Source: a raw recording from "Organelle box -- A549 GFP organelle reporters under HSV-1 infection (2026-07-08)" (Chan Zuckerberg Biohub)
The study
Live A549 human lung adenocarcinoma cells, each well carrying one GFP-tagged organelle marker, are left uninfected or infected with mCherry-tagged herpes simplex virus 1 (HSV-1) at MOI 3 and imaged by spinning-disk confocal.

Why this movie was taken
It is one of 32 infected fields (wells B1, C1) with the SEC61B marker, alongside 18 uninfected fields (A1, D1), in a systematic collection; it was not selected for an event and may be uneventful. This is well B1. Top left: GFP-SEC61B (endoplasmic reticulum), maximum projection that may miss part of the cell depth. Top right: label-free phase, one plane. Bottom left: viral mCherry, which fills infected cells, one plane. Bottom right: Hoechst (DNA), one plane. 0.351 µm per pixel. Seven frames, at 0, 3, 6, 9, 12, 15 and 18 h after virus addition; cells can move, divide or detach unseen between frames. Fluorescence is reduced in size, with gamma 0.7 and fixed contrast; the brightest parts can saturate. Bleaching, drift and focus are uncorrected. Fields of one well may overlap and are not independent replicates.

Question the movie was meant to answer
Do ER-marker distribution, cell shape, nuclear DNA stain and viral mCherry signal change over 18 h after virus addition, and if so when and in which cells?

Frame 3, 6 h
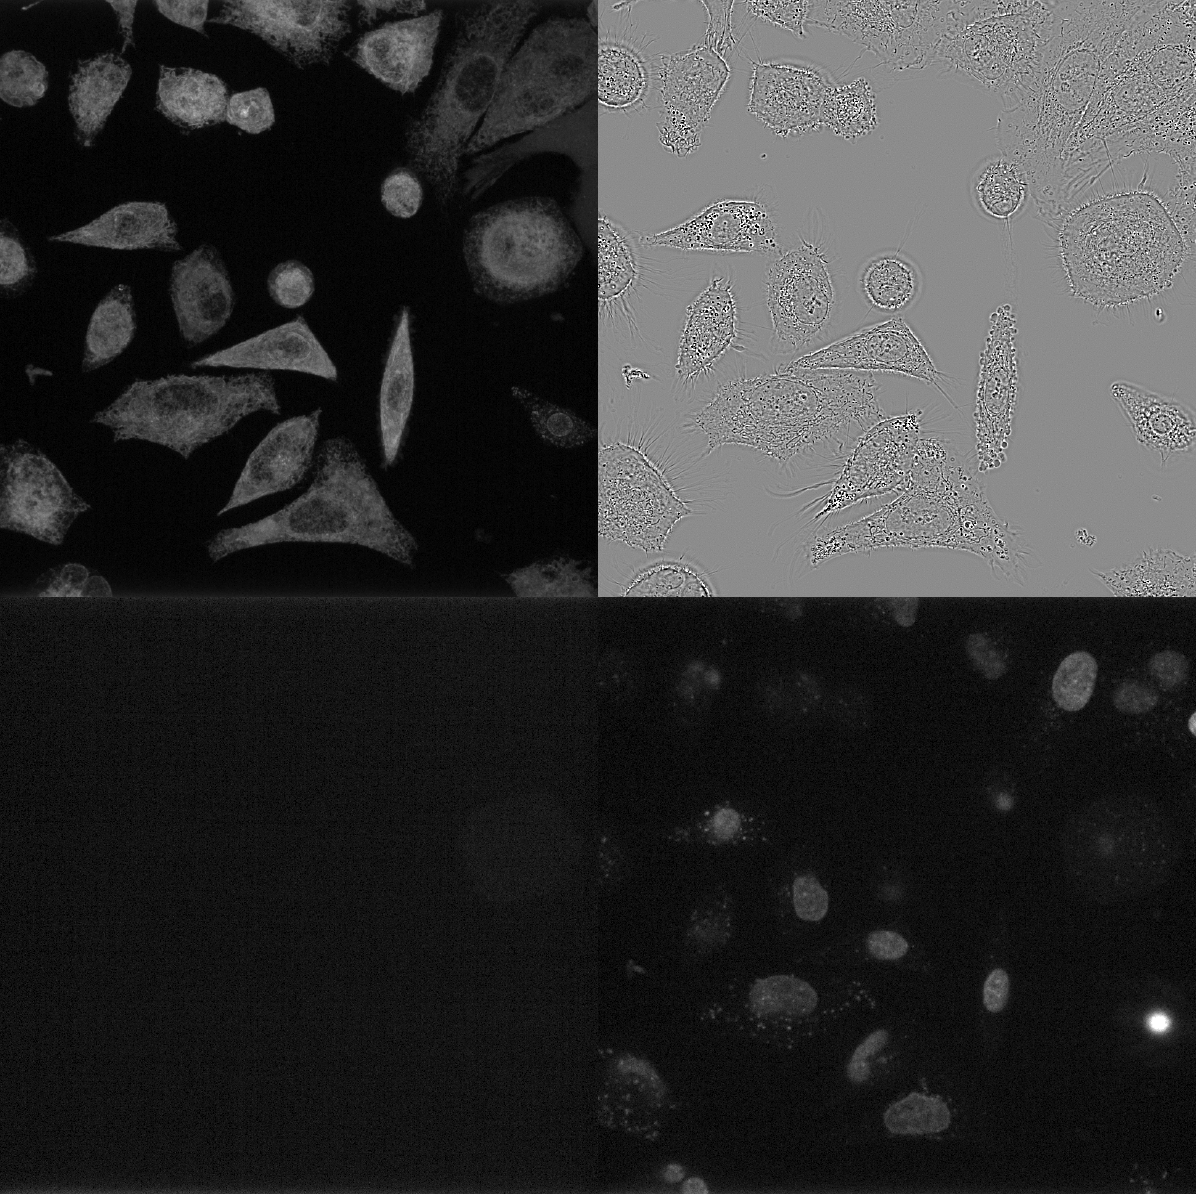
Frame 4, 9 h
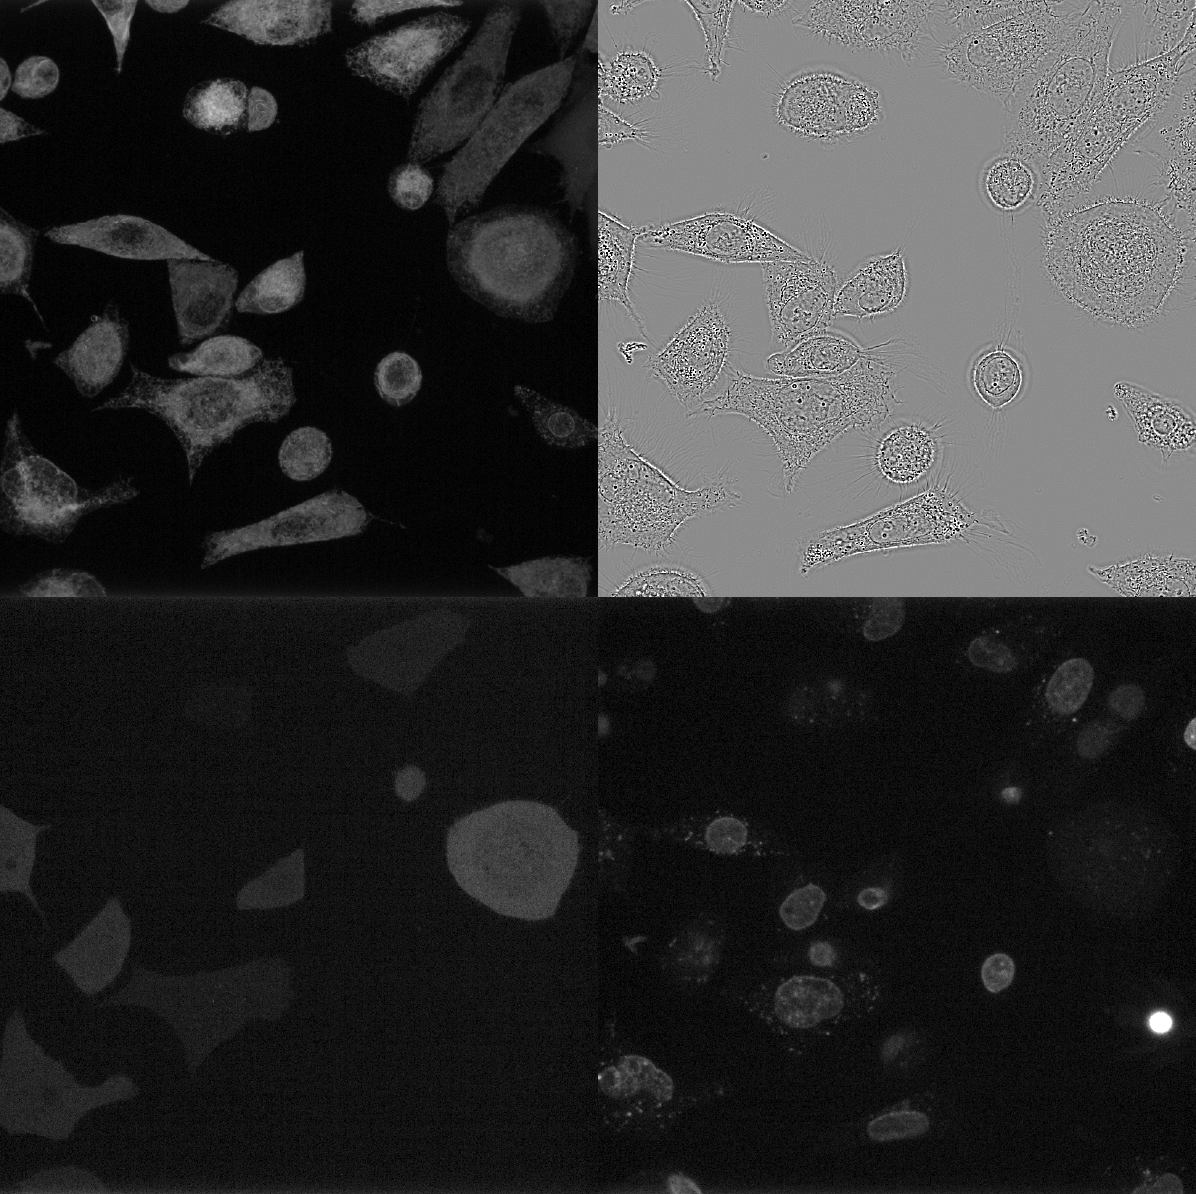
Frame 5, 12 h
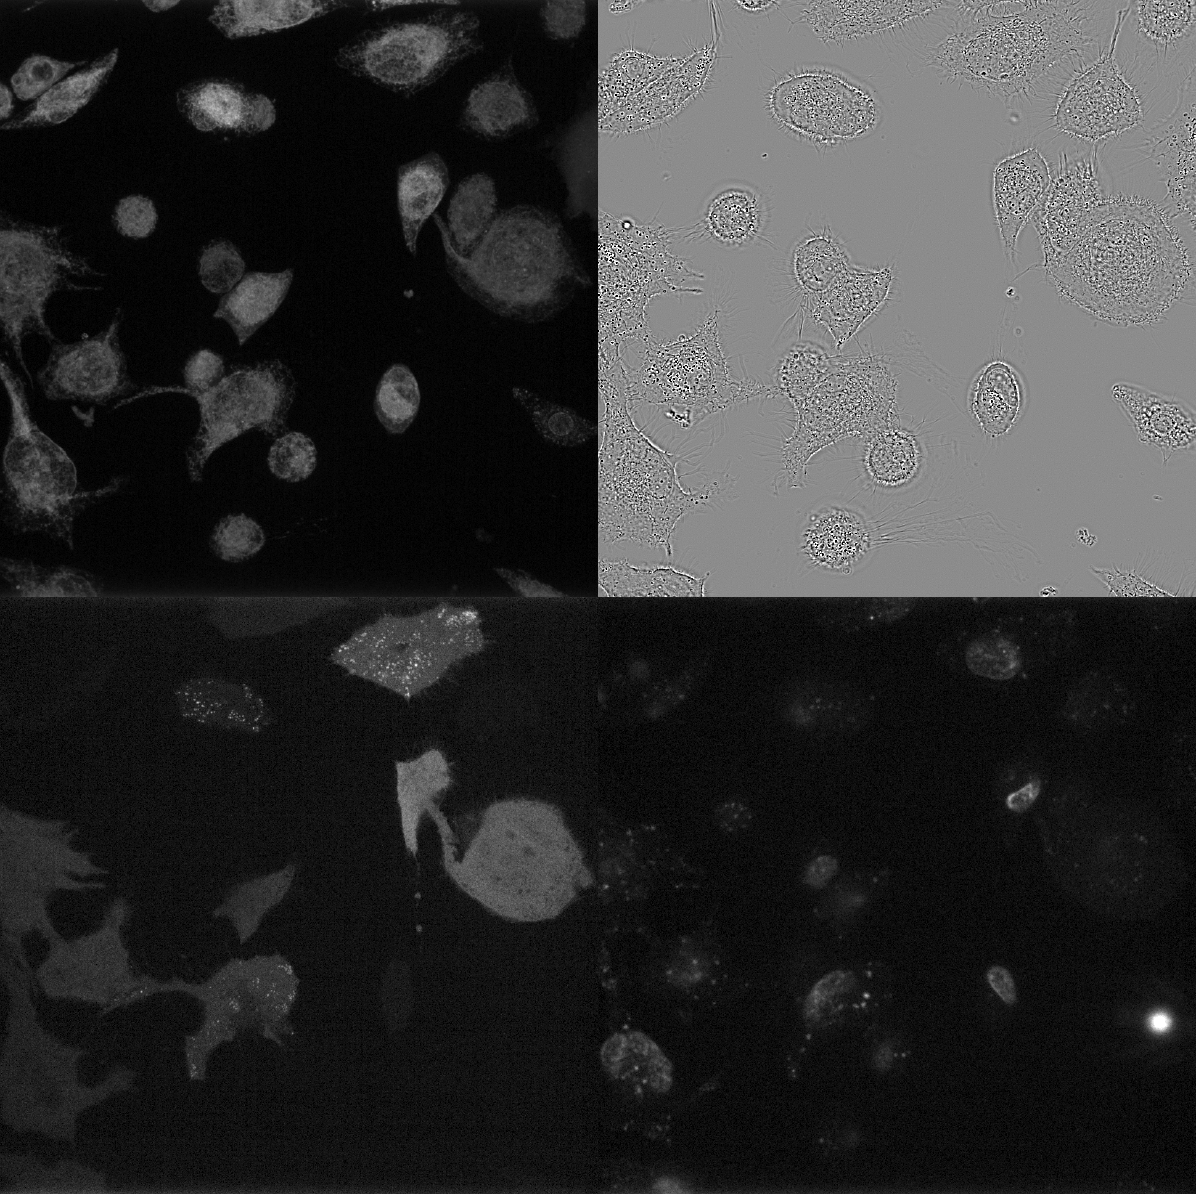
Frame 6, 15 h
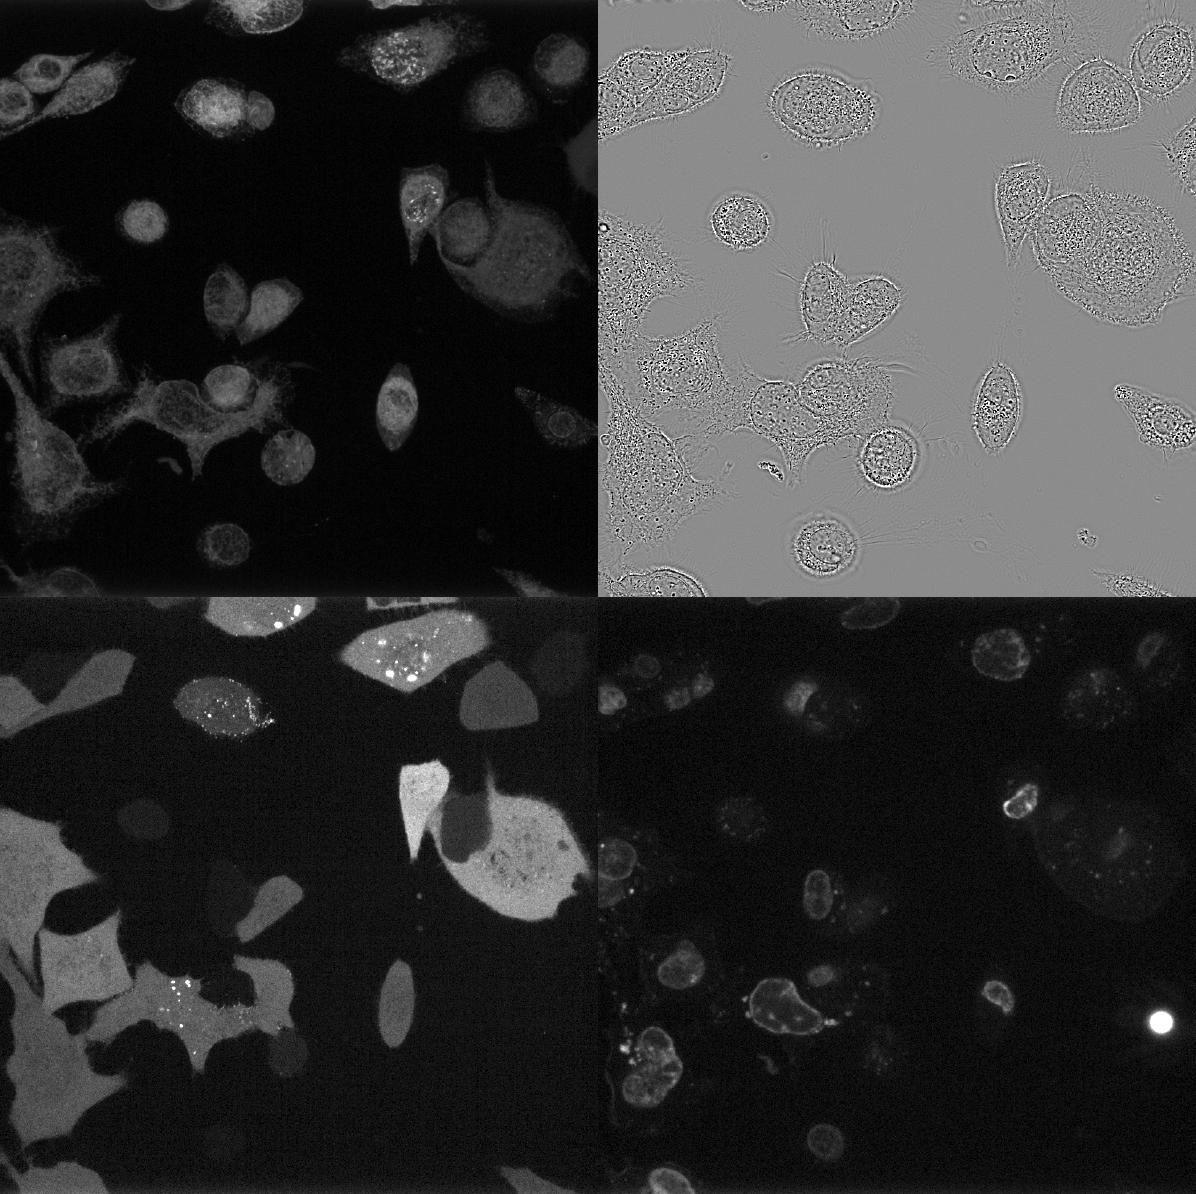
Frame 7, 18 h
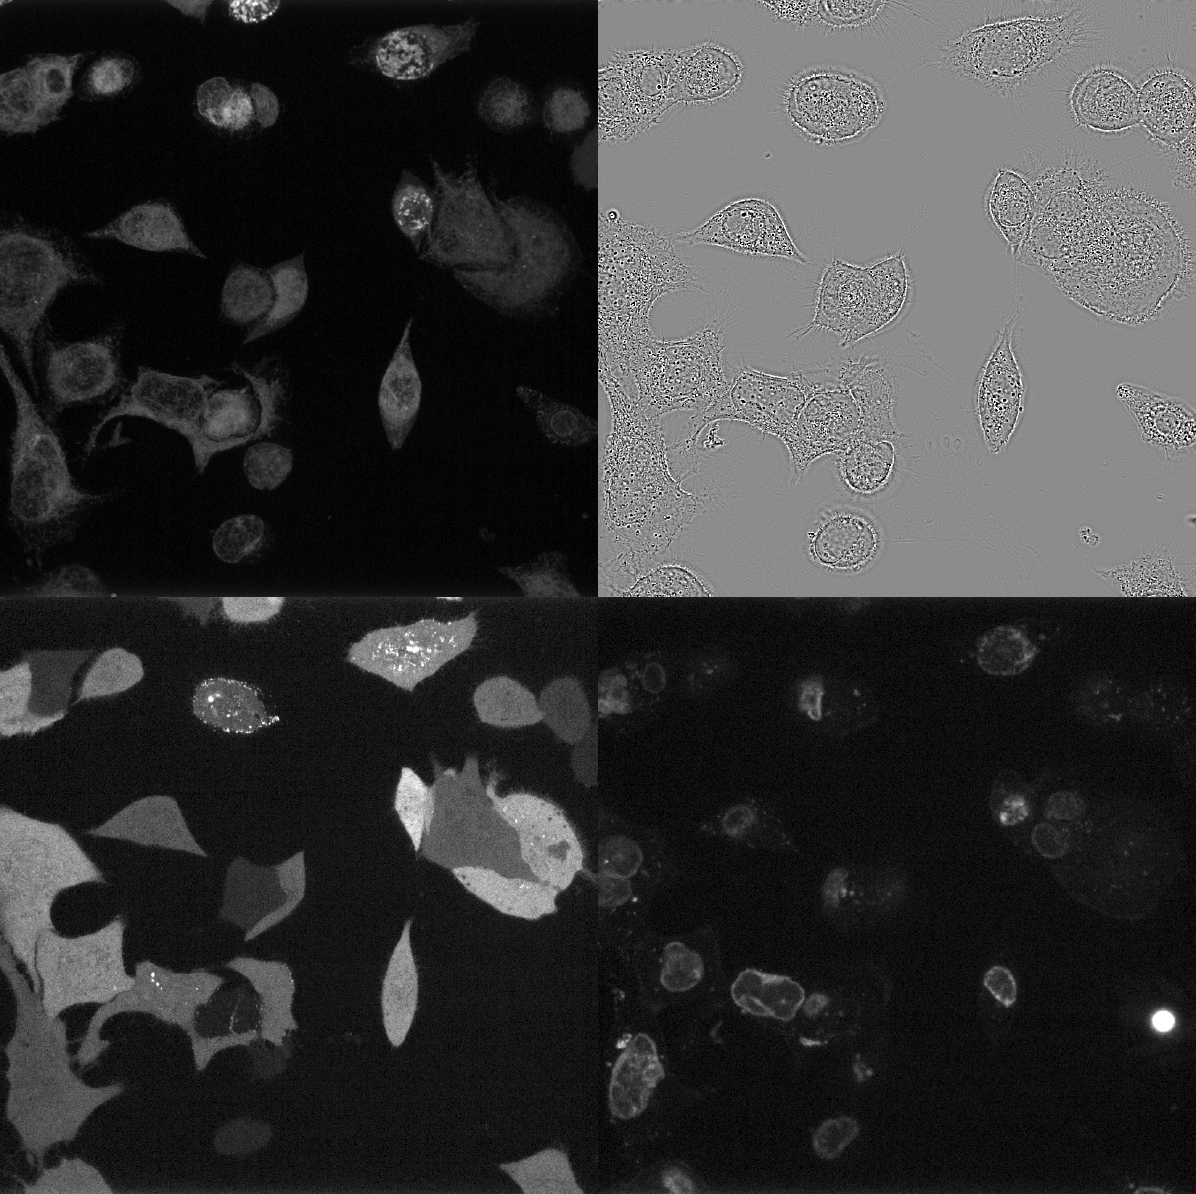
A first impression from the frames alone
SEC61B gathers into coarse patches over the nuclei of a few infected cells, but not in the giant cell that expressed first. Seen: from 15 h SEC61B forms bright patches over some nuclei, and by 18 h those in the flat cell are a clumped network. The giant cell has had mCherry longest and lacks them. My notes record similar patches in other infected fields and none in the uninfected ones examined. Known: HSV-1 remodels nuclear membranes during capsid export. Inference: folded or proliferating nuclear envelope or perinuclear ER, triggered by infection stage rather than reporter level. The maximum projection could also stack ordinary ER above a thickened cell.

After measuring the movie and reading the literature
Herpes infection clusters an ER protein at nuclei
Late after herpes simplex virus is added, mostly at 15 to 18 hours, an endoplasmic-reticulum protein gathers into bright dots and clumps over about one in five nuclei scored in infected fields (24 of 125 at 18 hours) and over none of 79 in uninfected fields.

Not tested: where in depth the signal lies, which membrane it is, and what causes it. The movies give a GFP projection and no lamin, capsid or egress label.

What is seen is a late change in SEC61B. In the main movie the flat and teardrop cells have smooth ER over the nucleus at 12 h and bright dots at 15 h; a top-edge cell follows at 18 h. Texture over the nucleus doubles (0.22 to 0.43 and 0.19 to 0.38, 12 to 15 h) but stays at 0.15 in the giant cell, which showed mCherry first.

Label-hidden scoring at 18 h gave 24 of 125 nuclei in four infected fields from two wells and 0 of 79 in two uninfected fields. Infected nuclei scored 0/54 at 9 h, 1/69 at 12 h and 5/70 at 15 h; uninfected 0/107. Masking was imperfect, and the automatic detectors were poor: one saw no infected excess, the other a noisy one.

Could the display have made it? Saturation and mCherry bleed-through do not account for it, though one of nine views correlates at 0.25. Projection could overlay ER on the nucleus, and uninfected fields have too few rounded interphase cells to dismiss this fully. Uninfected mitotic cells also show coarse bright SEC61B, in a central bar or rosette. Still, most rounded infected neighbours lack dots, and spots lie mainly within the nuclear outline in six measured nuclei, without clear rim enrichment.

The trigger is not found. All 24 patched nuclei are mCherry positive, but so are 80 of 97 unpatched ones; mCherry is higher in patched nuclei (0.346 v 0.204), against the first reader's contrast of stage and reporter level. Hollowing of the DNA stain does not predict patches (p=0.97). Two apparent fused pairs each have one patched and one unpatched nucleus under similar mCherry. They were noticed because they differed; a binucleate cell elsewhere has no patches, and one neighbour may only lag. Nucleus-level control is therefore a lead.

My best reading is late nuclear-envelope remodelling, about 65%. The nearest paper, PMC6107581, shows nuclear-rim puncta of ESCRT-III in HSV-1-infected cells, but without the ER protein calnexin. VAPB enrichment (PMC6406291) and Us3-null membrane folds (PMC4306828) are related; cryo X-ray tomography saw no dramatic envelope change (PMC9262197). New here is coarse SEC61B clumping with its time course. The archive's 3D GFP stacks, then lamin and UL34 staining, would decide.

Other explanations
1. Ordinary ER stacked by the maximum projection over a thick cell (about 10%). The GFP panel is a projection, so it could brighten or overlay ER and cannot tell above, within or below the nucleus. Against it as sole cause: discrete dots, not a smooth dome; most rounded mCherry-positive cells lack them. Weakness: uninfected fields hold few rounded interphase cells, so the first reader's rounded-control test is not properly met; and uninfected mitotic cells do show coarse bright SEC61B, as a central bar or rosette, scored as different by shape.
2. Compressed perinuclear ER or ER whorls on the outer nuclear surface (about 20%). SEC61B cannot tell this from envelope change. Against: mostly within the Hoechst outline, though Hoechst is one plane.
3. Clustering of overexpressed GFP-SEC61B in sick or dying cells (about 10%). For: GFP median higher in patched nuclei (0.150 v 0.098, partly from the patches); dim giant cell lacks them. Against: very bright uninfected cells in A1_6 lack them; many patched cells stay spread. A tag effect needing infection is not excluded.
4. Bleed-through or saturation (under 3%): 8 of 9 views show no positive match with mCherry; one gives 0.25.
5. Viral expression level: weak association overall, inconsistent by field (top mCherry quartile 2/6, 5/13, 2/5 but 0/8 in C1_7).

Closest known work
Nearest: PMC6107581 (opened in passages). HSV-1 in HeLa moves CHMP4B-EGFP to puncta at the nuclear rim with UL31/UL34 and lamin A/C; ESCRT-III loss gives aberrant puncta and INM invaginations. Same: infection-induced punctate nuclear-envelope domains. Differs: those puncta were not associated with the ER/ONM protein calnexin, aberrant folds needed depletion, no SEC61B.
PMC6406291 (opened in passages): the ER protein VAPB concentrates at the nuclear envelope in HSV-1-infected HeLa. Differs: no coarse clumps over time; SEC61B not found in the passages read.
PMC4306828 (opened in passages): Us3-null HSV-1 makes INM folds and invaginations by EM. Same candidate structure; mutant virus, Vero.
PMC9262197 (opened in passages): cryo X-ray tomography of HSV-1 U2OS cells saw no dramatic change in nuclear-envelope integrity; evidence against large remodelling, other cell line.
PMC8146395, PMC8706699, PMC6468031 (reviews opened in passages): host proteins at the nuclear membrane, egress-complex aggregates in mutants; no SEC61 passage returned.
PMC12548478 (opened in passages): KSHV expands nucleoplasmic reticulum; VAPA marks Type II.
PMC6681629 (abstract only): nuclear membranes proliferate with Us3-null HSV-1.
Left as new: late coarse SEC61B clumping over nuclei in a minority of infected A549 cells, with a time course.

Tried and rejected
Spot-cluster detector: failed, as many clusters in uninfected fields. Automatic nuclear CV: confounded by vesiculated cells, debris and sparse ER. mCherry-dot match: none in 8 of 9 views. GFP-Hoechst correlation: mixed, -0.34 to 0.28, so no claim that patches fill chromatin gaps. Hoechst rim/core: no prediction. mCherry quartile: inconsistent. Rim enrichment of spots: not clear. Nucleus-autonomous control: kept only as a lead, 2 selected pairs.

